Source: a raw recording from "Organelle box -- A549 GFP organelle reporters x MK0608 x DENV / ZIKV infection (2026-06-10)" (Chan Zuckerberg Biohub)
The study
Live A549 human lung adenocarcinoma cells carry one GFP organelle marker and one mCherry virus reporter. Wells combine dengue, Zika or no infection with MK-0608, an inhibitor of viral genome replication, or its solvent DMSO.

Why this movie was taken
It is one of 11 fields of the dengue plus DMSO (vehicle) condition; fields of one well may overlap and are not independent replicates. Other wells with this marker are dengue plus 30 µM MK-0608, and uninfected with either drug or DMSO. Top left: GFP-G3BP1, a stress granule marker (maximum projection, perhaps not the full cell depth). Top right: label-free phase, one plane. Bottom left: mCherry pAL40, a dengue infection sensor; from general knowledge, not the record, such sensors are anchored in the endoplasmic reticulum and move to the nucleus when cut by viral protease. Bottom right: merge, GFP green, mCherry magenta. Spinning-disk confocal, 0.352 µm per pixel. Four frames, at 0, 6, 12 and 18 h after the first; filming began a few hours after virus was added, dose not given. Contrast is fixed with gamma 0.7; bright parts can saturate. Bleaching, drift and focus are uncorrected, and cells can move, divide or detach unseen between frames.

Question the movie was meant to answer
In dengue-exposed cells without the antiviral, do the distributions of G3BP1 and of the sensor change over time, and if so, how and in which cells?

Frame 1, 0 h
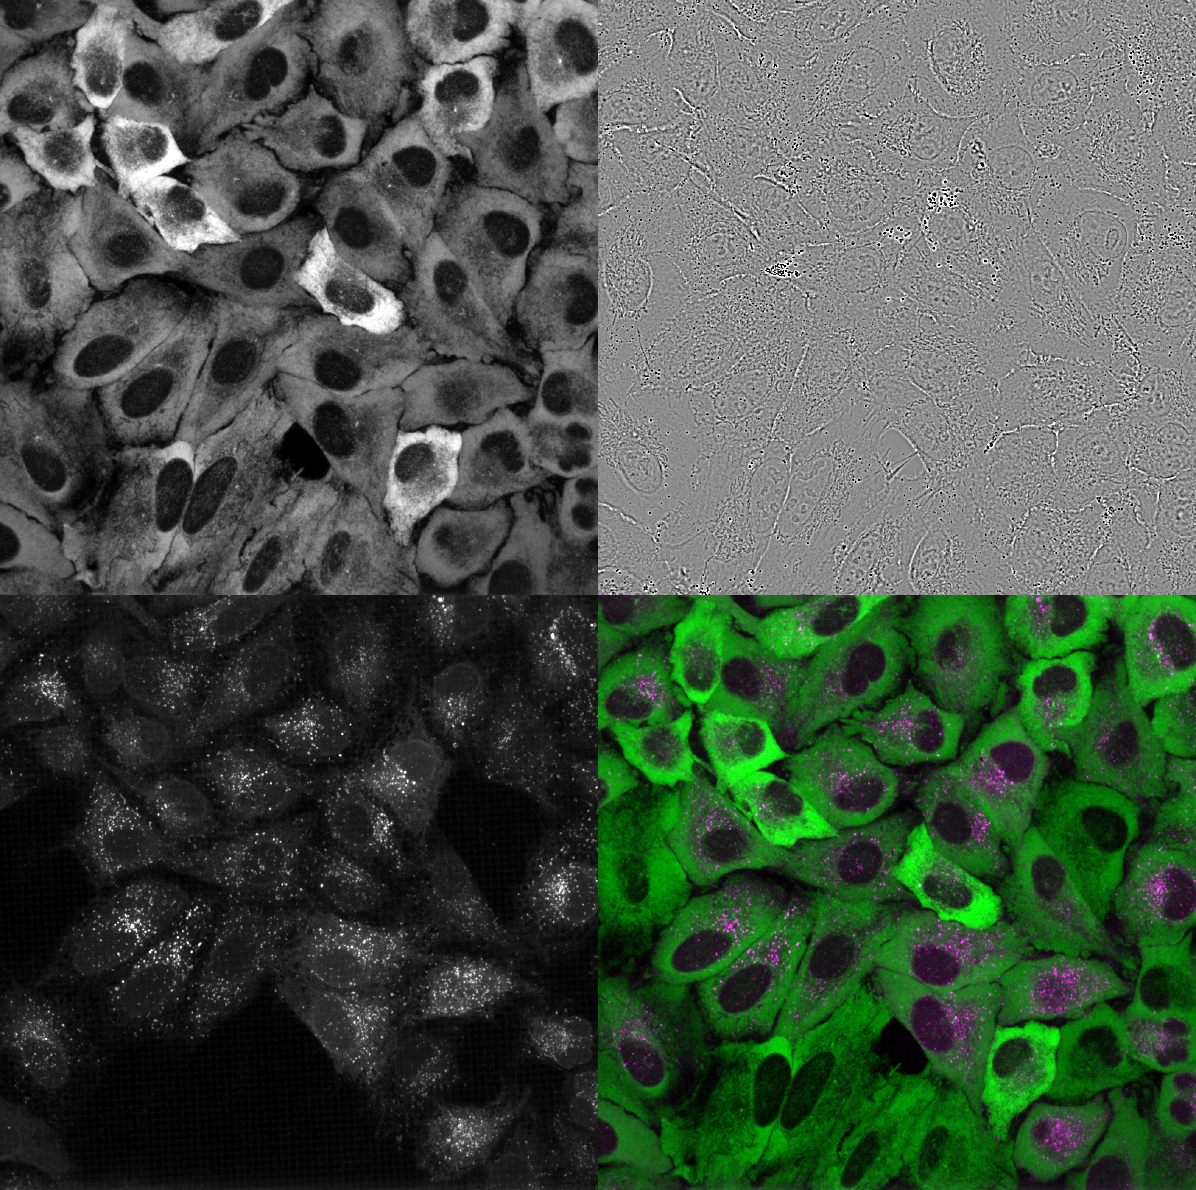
These A549 lung epithelial cells carry two reporters of a dengue infection that should still be early. G3BP1 is a cytosolic RNA-binding protein. When translation stalls and untranslated mRNA accumulates, it normally condenses with that mRNA into stress granules; in other human cells dengue represses host translation yet suppresses this response (PMC5225315). Dengue translates and copies its genome on endoplasmic reticulum membranes, where its protease should cut the sensor and free mCherry to enter the nucleus. With only DMSO present, replication is unchecked, so the movie tests whether either protein relocates, and in which cells.

At present the nearly confluent cells look unstressed: G3BP1 is diffuse through the cytoplasm and largely excluded from nuclei, and the few faint specks near some nuclei are not convincing stress granules. A handful of cells are much brighter throughout, which probably reflects higher expression. Most nuclei are oval, but several are already indented or lobed. Intact sensor forms a weak network through the cytoplasm and a rim around many nuclei, as expected for a protein held in the endoplasmic reticulum and nuclear envelope. Much brighter perinuclear puncta lie over it and may be aggregates or lysosomal mCherry. No nucleus is strongly filled, so there is no clear sign of protease activity yet. Several G3BP1-positive cells have almost no sensor, so infection there could go unreported.

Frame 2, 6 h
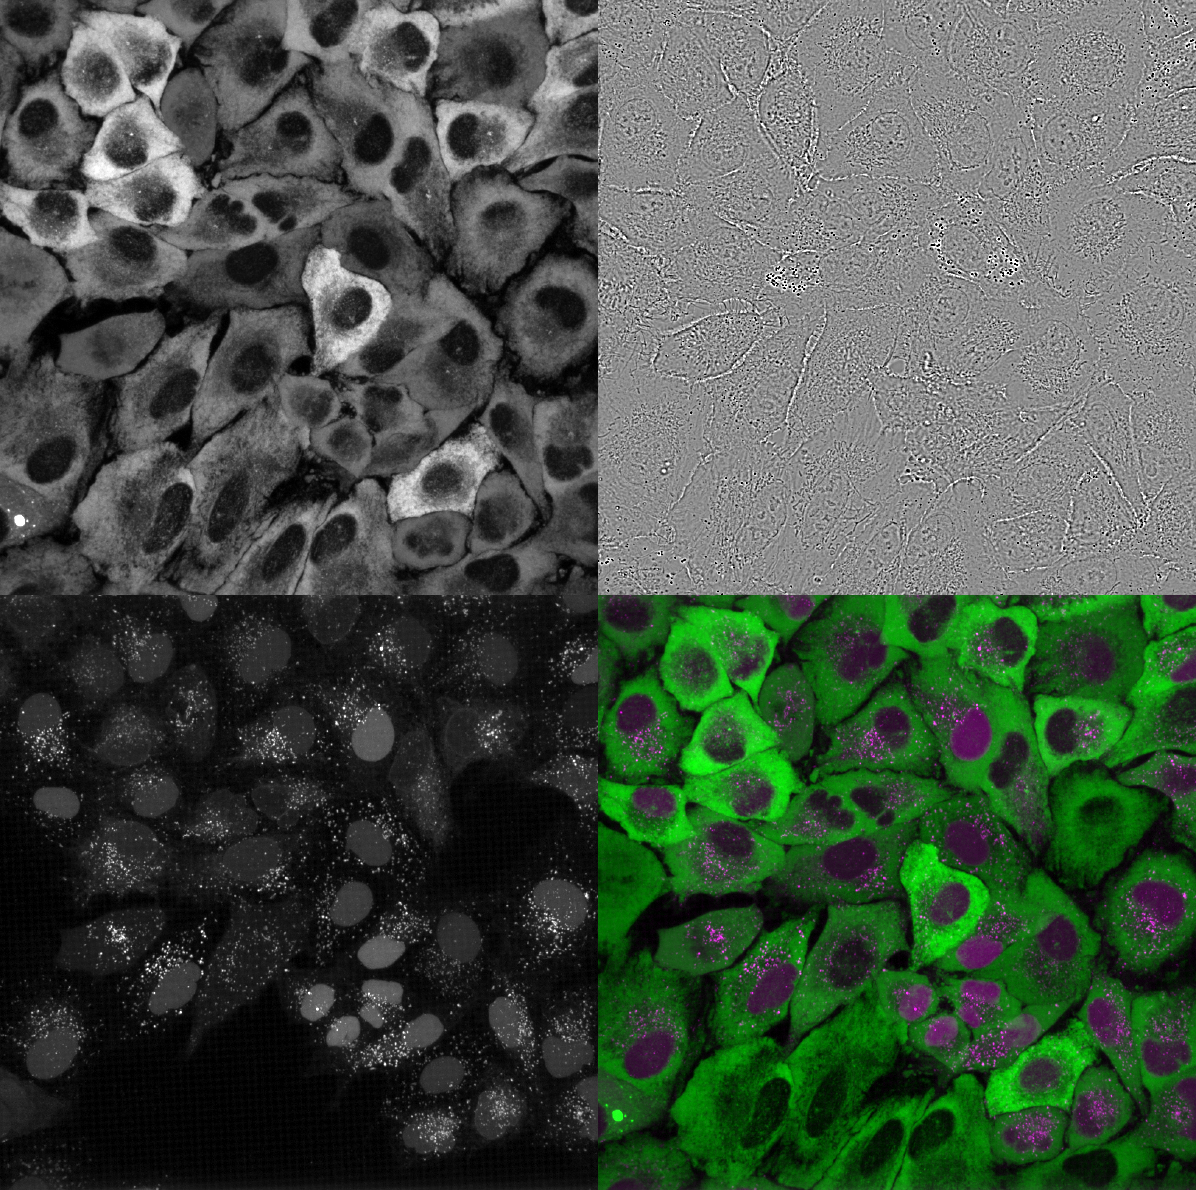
Dengue protease now appears to be active in many sensor-expressing cells: mCherry fills their nuclei evenly, as expected once the cut sensor leaves the endoplasmic reticulum for the nucleus. The response is uneven, strongest in a cluster of small cells and a few others, weak or absent elsewhere, probably reflecting differences in viral protein and sensor level. The perinuclear puncta persist, suggesting a pool the protease does not readily release. Cells with almost no sensor have dark nuclei, which says nothing about their infection. Spontaneous cleavage is an unlikely cause, because nuclei in a compared uninfected DMSO field keep only the rimmed, unfilled pattern at this time.

G3BP1 stays diffuse in the cytoplasm of nearly all cells, including those with filled nuclei, so sensor release is not accompanied by widespread stress granules. One cell at the field edge has a large, intense G3BP1 body with a few small satellites; it could be a stress granule or an aggregate, and its nucleus is not clearly sensor-filled. Two smooth-edged cells have G3BP1 spread across the nuclear area with no sharp nuclear border; they are probably dividing, when mixing of nucleus and cytoplasm makes the sensor hard to score. Cells have moved too far for most to be matched confidently.

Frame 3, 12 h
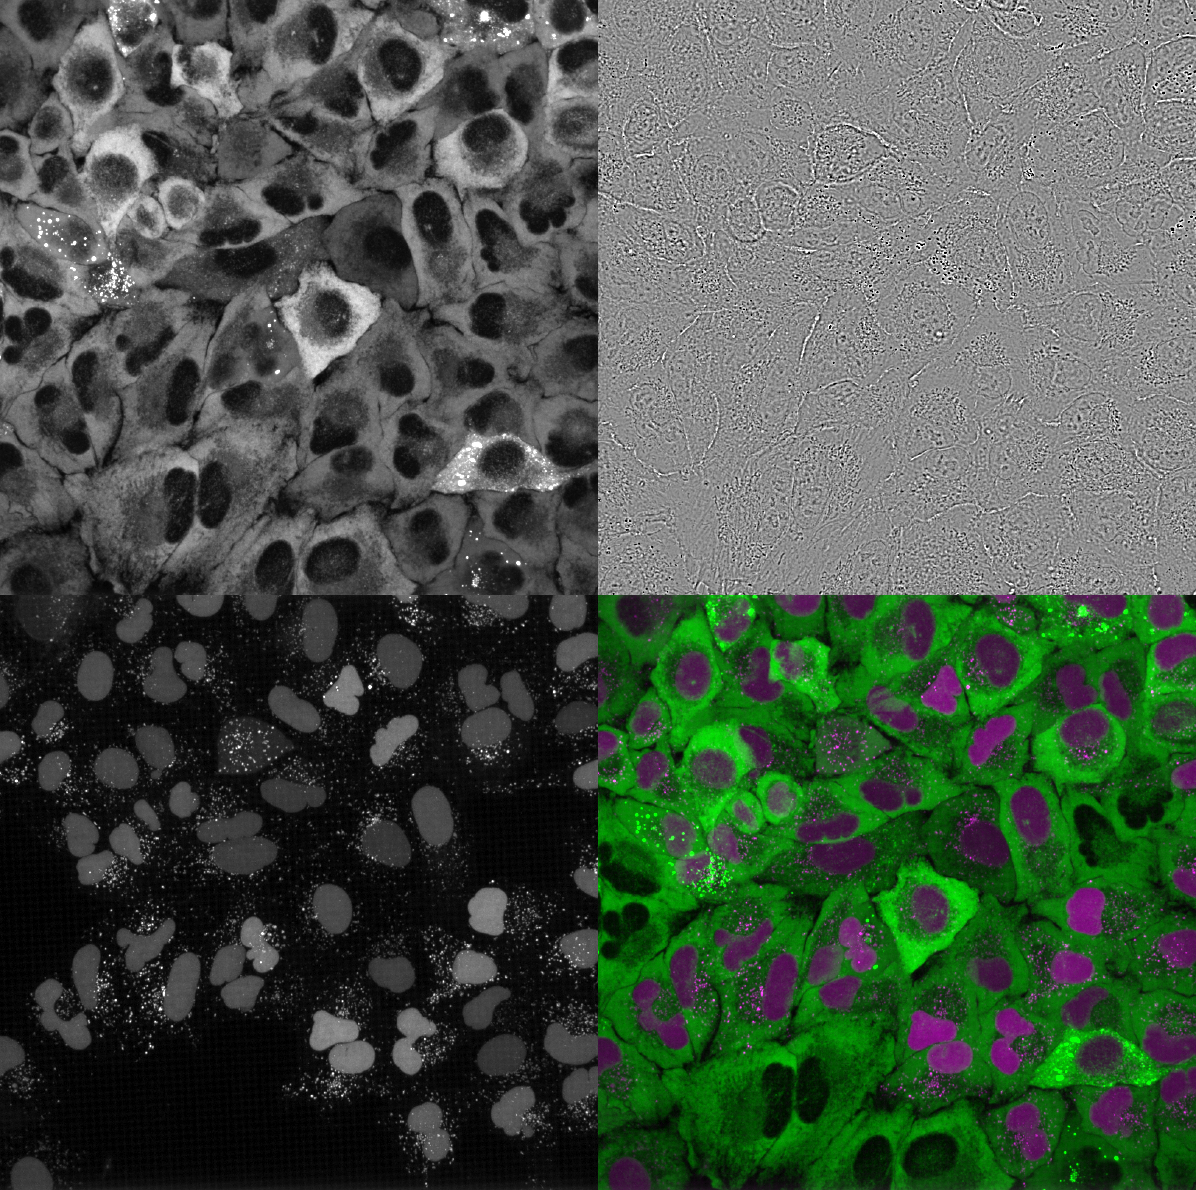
Sensor cleavage has spread to most sensor-expressing cells: their nuclei are now filled and the endoplasmic reticulum haze has fallen well below half its level at the start, as expected if dengue protease has cut much of the releasable pool. Uninfected cells show no such fall, so bleaching does not explain it. One smooth-edged cell in the upper middle has mCherry spread evenly through its whole body, and G3BP1 there shows no sharp nuclear border. It is probably dividing, so its mCherry may be released but unconfined, rather than still anchored. A cell at the upper left edge, with haze around a dim nucleus, is a better candidate for incomplete release. Many nuclei are kidney-shaped or lobed, often around a G3BP1-poor perinuclear zone. Viral replication membranes, which gather beside the nucleus in other flavivirus-infected cells (PMC10754076), could contribute, but uninfected cells in this experiment have similar nuclei, so shape alone does not mark infection.

G3BP1 has condensed into multiple bright foci in roughly half a dozen cells, probably stress granules. Most have sensor-filled nuclei, but at least one near the lower edge does not. Most cells with filled nuclei, including a bright central one, keep G3BP1 diffuse, so protease activity alone does not predict granules; viral suppression or transient assembly could explain this.

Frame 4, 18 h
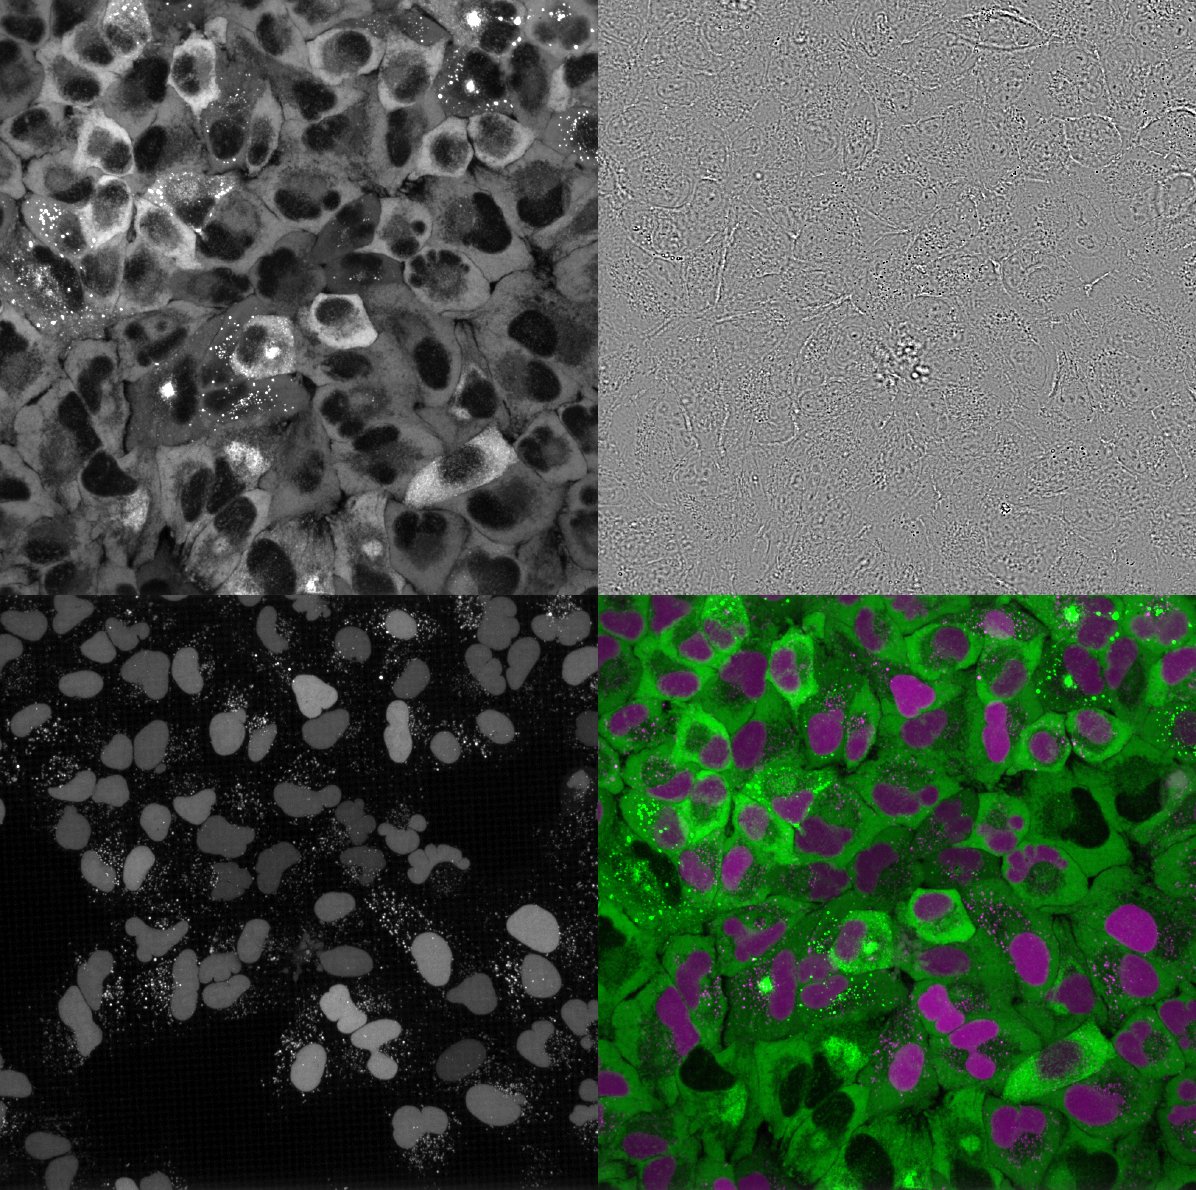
Dengue infection now looks close to saturating the sensor: nearly every sensor-expressing nucleus is filled and little cytoplasmic haze remains. Filled nuclei are only slightly brighter than at 12 h, so further protease activity would register weakly. The perinuclear puncta persist. Several nuclei curve around rounded G3BP1-poor zones, and one right of centre is scalloped along such a zone. Growing viral replication membranes could displace cytosol there, but neither reporter identifies those membranes, and lobed nuclei beside dim perinuclear cytoplasm also occur in uninfected cells. The few sharply bounded zones are the stronger candidates for a viral effect.

G3BP1 has condensed in more cells, still a minority, and in more varied forms. Some hold scattered granules, others a large compact body beside the nucleus, perhaps merged granules or an aggregate; hazy patches in sensor-poor cells near the lower edge are less certain. Foci occur with both filled and sensor-dark nuclei, while most filled cells stay diffuse. Cells with multiple foci were absent or rare in the uninfected and MK-0608 fields compared, so the condensation accompanies uninhibited infection. A bright lower-right cell resembling the granular one at 12 h is now only finely grainy, which would fit disassembly if it is the same cell.

Near the centre, a blebbed cluster in phase with faint mCherry is probably a dying cell or its remnants; its cause is unknown.

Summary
Dengue translates and copies its genome on endoplasmic reticulum membranes. There its protease should cut the sensor and send mCherry into the nucleus. G3BP1 is a cytosolic protein that joins stalled mRNA in stress granules.

At 0 h G3BP1 was diffuse, and the sensor formed perinuclear puncta over a weak reticular haze with nuclear rims and no strongly filled nuclei. By 6 h many sensor-expressing nuclei had filled to varying degrees, consistent with protease activity, while G3BP1 stayed diffuse except for one cell with a large body. By 12 h most of these nuclei were filled and the haze had dropped well below half its starting level, and roughly half a dozen cells had multiple G3BP1 foci. By 18 h nuclear filling was almost universal among sensor-expressing cells. Foci had appeared in more cells, still a minority, as scattered granules or compact bodies. Many nuclei curved around G3BP1-poor zones at 12 and 18 h, but lobed nuclei were already present at 0 h and are also common in uninfected cells. The sensor puncta persisted throughout.

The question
Largely answered for this well. Both distributions change, but on different schedules and in different proportions of cells. The sensor moves from cytoplasm to nucleus in many expressing cells by 6 h and nearly all by 18 h; cells lacking sensor cannot be scored. G3BP1 moves from diffuse to focal in a minority, clearly at 12 and 18 h, in cells with filled or sensor-dark nuclei, while most filled cells stay diffuse. A sister field of the same well shows the same late sequence.

Comparison fields support a role for infection. In two uninfected fields, one with each drug condition, nuclei do not fill progressively and the haze does not fade. In two fields of one MK-0608 well, dengue-exposed nuclei fill later, mostly at 12 to 18 h, so the drug delays sensor release without abolishing it. Cells with multiple G3BP1 foci are absent or rare in uninfected fields; under MK-0608 they are few but do occur, including one at 0 h. Granules are therefore linked to uninhibited infection but not unique to it. Each condition was compared in one well only, and six-hour gaps prevent most cells from being matched, so short-lived granules and the order of events within a cell are unknown.

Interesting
1. Some rounded, sharply bounded G3BP1-poor zones indent the nucleus at 18 h. Replication membranes may displace cytosol there; dengue does replicate in perinuclear compartments in other cells (PMC10754076). The zones are clear, their cause a guess, and nuclear lobing by itself is not a sign of infection because uninfected cells show it. Test: stain double-stranded RNA, NS3 and lamin, and score zones blind against uninfected and MK-0608 wells.

2. G3BP1 forms both scattered granules and large juxtanuclear bodies, and several of these cells have dim surrounding cytoplasm. The bodies could be merged granules or irreversible aggregates that deplete soluble G3BP1. I am fairly sure of the forms, unsure of their nature. Test: frequent imaging, photobleaching recovery, cycloheximide, and staining for polyA RNA and eIF3.

3. Sensor puncta outlast the cytoplasmic haze, suggesting a protease-inaccessible pool, perhaps lysosomal mCherry, which resists acid and degradation there (PMC3931630). Uninfected cells have the same puncta, so they are not a product of infection. Persistence is clear, identity a guess. Test: LAMP1 staining and an uncleavable sensor.

